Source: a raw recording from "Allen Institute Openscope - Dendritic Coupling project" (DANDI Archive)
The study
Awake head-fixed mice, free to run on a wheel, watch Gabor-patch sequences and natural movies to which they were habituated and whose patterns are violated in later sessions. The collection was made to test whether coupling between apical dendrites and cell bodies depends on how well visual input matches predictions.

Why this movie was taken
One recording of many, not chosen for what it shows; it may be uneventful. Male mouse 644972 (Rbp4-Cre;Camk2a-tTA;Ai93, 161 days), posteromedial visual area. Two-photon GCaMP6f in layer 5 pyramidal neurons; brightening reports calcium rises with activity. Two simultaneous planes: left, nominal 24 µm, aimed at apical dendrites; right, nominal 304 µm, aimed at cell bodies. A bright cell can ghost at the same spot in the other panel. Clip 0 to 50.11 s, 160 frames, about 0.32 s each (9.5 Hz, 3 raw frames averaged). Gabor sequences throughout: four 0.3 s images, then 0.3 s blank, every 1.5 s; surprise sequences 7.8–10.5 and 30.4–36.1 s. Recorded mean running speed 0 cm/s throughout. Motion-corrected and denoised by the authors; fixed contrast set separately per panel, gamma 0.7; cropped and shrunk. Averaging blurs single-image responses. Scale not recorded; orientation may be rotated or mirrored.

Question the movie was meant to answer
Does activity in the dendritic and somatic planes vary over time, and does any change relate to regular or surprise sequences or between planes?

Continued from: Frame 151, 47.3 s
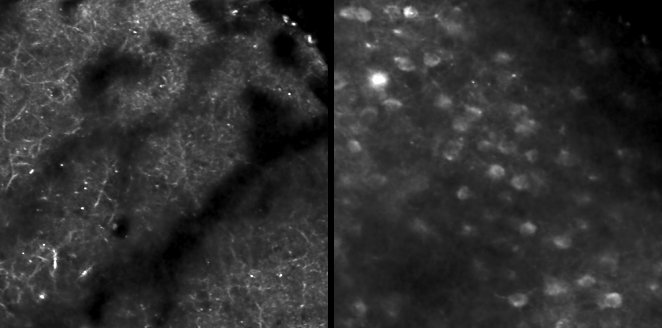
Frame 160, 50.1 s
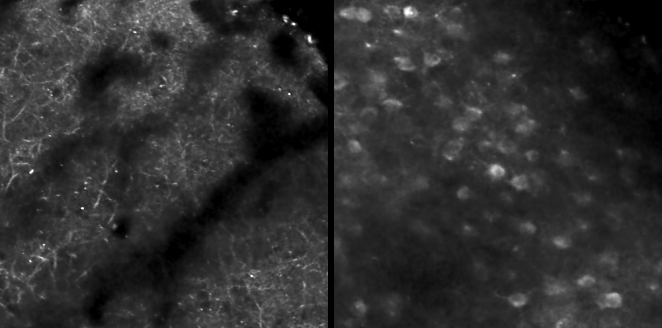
Layer 5 and layer 1 share another wide tuft event, then a smaller familiar one, before a last neuron fires. By 47.9 s a blurred soma in the sparser tissue brightens, as does a lower soma near the field edge, while several separate tuft segments light up across layer 1. One spreading tuft is possible, but some of these segments also rose with the lower soma at 42.9 s while the blurred soma was silent, so at least two cells probably take part. The segments stay bright at 48.2 s and are mostly gone by 48.5 s, while the blurred soma peaks at 48.2 s and fades more slowly, again fitting quicker clearance in thin dendrites.

At 48.5 to 48.8 s the tuft group seen at 2.2, 14.2 and 42.5 s lights up once more, and the soma cut off by the field edge rises with it again. The upper soma's calcium falls gradually from 47.3 s. At 49.8 to 50.1 s a ring-shaped central soma rises without a visible tuft partner, near an estimated sequence onset.

Across the clip, some somata and tuft branches keep the same partner over several events, whereas other somatic bursts have none in view. The widest late events occur well after surprise, and two surprises give no clear evidence of altered coupling.

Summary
Layer 5 pyramidal neurons gather local and feedforward input near the soma and much feedback in their layer 1 tufts. From other work, backpropagating spikes or dendritic calcium spikes can link the two ends; in V1, almost all tuft events appear in the soma, but at least 40% of somatic events fade before the distal tuft (PMC6974354). Here, with the mouse still, individual neurons mostly fired in turn, over shallow shared rises near 27.5 and 41 to 45.5 s.

Three somata repeatedly matched the same layer 1 segments. A lower soma fired at 12.0 and 43.2 s, each time with the same long branch and short branched segment. A soma at the central cluster's border matched a branch beside a vessel at 6.6, 7.6, 16.1, 17.0 and 39.4 s, more weakly at 27.7 s, but not at 29.0 s. A soma cut off by the field edge rose with one tuft group from 2.2 to 48.8 s.

Activity thinned from about 20 to 26 s and from about 33 s, within the second surprise, to about 39 s. From 39.4 s many neurons burst in succession, with wide tuft events at 42.5 and 47.9 s. Tuft signals often faded before somatic ones, fitting faster clearance in thin dendrites.

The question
Partly. Activity in both planes clearly varies over time: compare 0.0 s with 14.2 and 42.5 s. The planes are related, because particular somata and branches rise together again and again, more consistently than shifting their timing would allow. That makes shared cells likely, although the trunks are unseen. Coupling is not fixed: at 36.6 s the soma that fired with a branched tuft at 10.4 s fires without it.

No relation to surprise is clear. The first surprise was moderately active; the second was quiet, but quiet began gradually, outlasted it and also occurred during regular sequences. In another session from this mouse the second surprise was, if anything, more active than average. Rises fell at varied points in the estimated 1.5 s cycle, and averaging blurs single-image responses. Two surprises are too few.

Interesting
1. The tuft group at 2.2, 12.6, 14.2, 42.5, 45.7 and 48.5 s, and weakly at 32.1 s, always rises with the soma cut off by the field edge, which also fires without it at 9.5 and 26.2 s. The pairing is fairly certain, one shared cell likely. Tracing trunks in a volume would test this.

2. The border soma's tuft segments follow its strong bouts at 16.1 and 17.0 s but barely its burst at 14.2 s and not that at 29.0 s. High-frequency firing may be needed to invade the tuft, as slice recordings suggest (PMC6974354); tuft input could also differ. Confidence is moderate. Sparse labelling with somatic voltage recording would help.

3. Close neighbours often fire separately, including the edge pair (26.2 and 30.9 s). They may receive different inputs or have different preferences. The independence is moderately certain, its cause unknown. Mapping their tuning and shared inputs would test this.

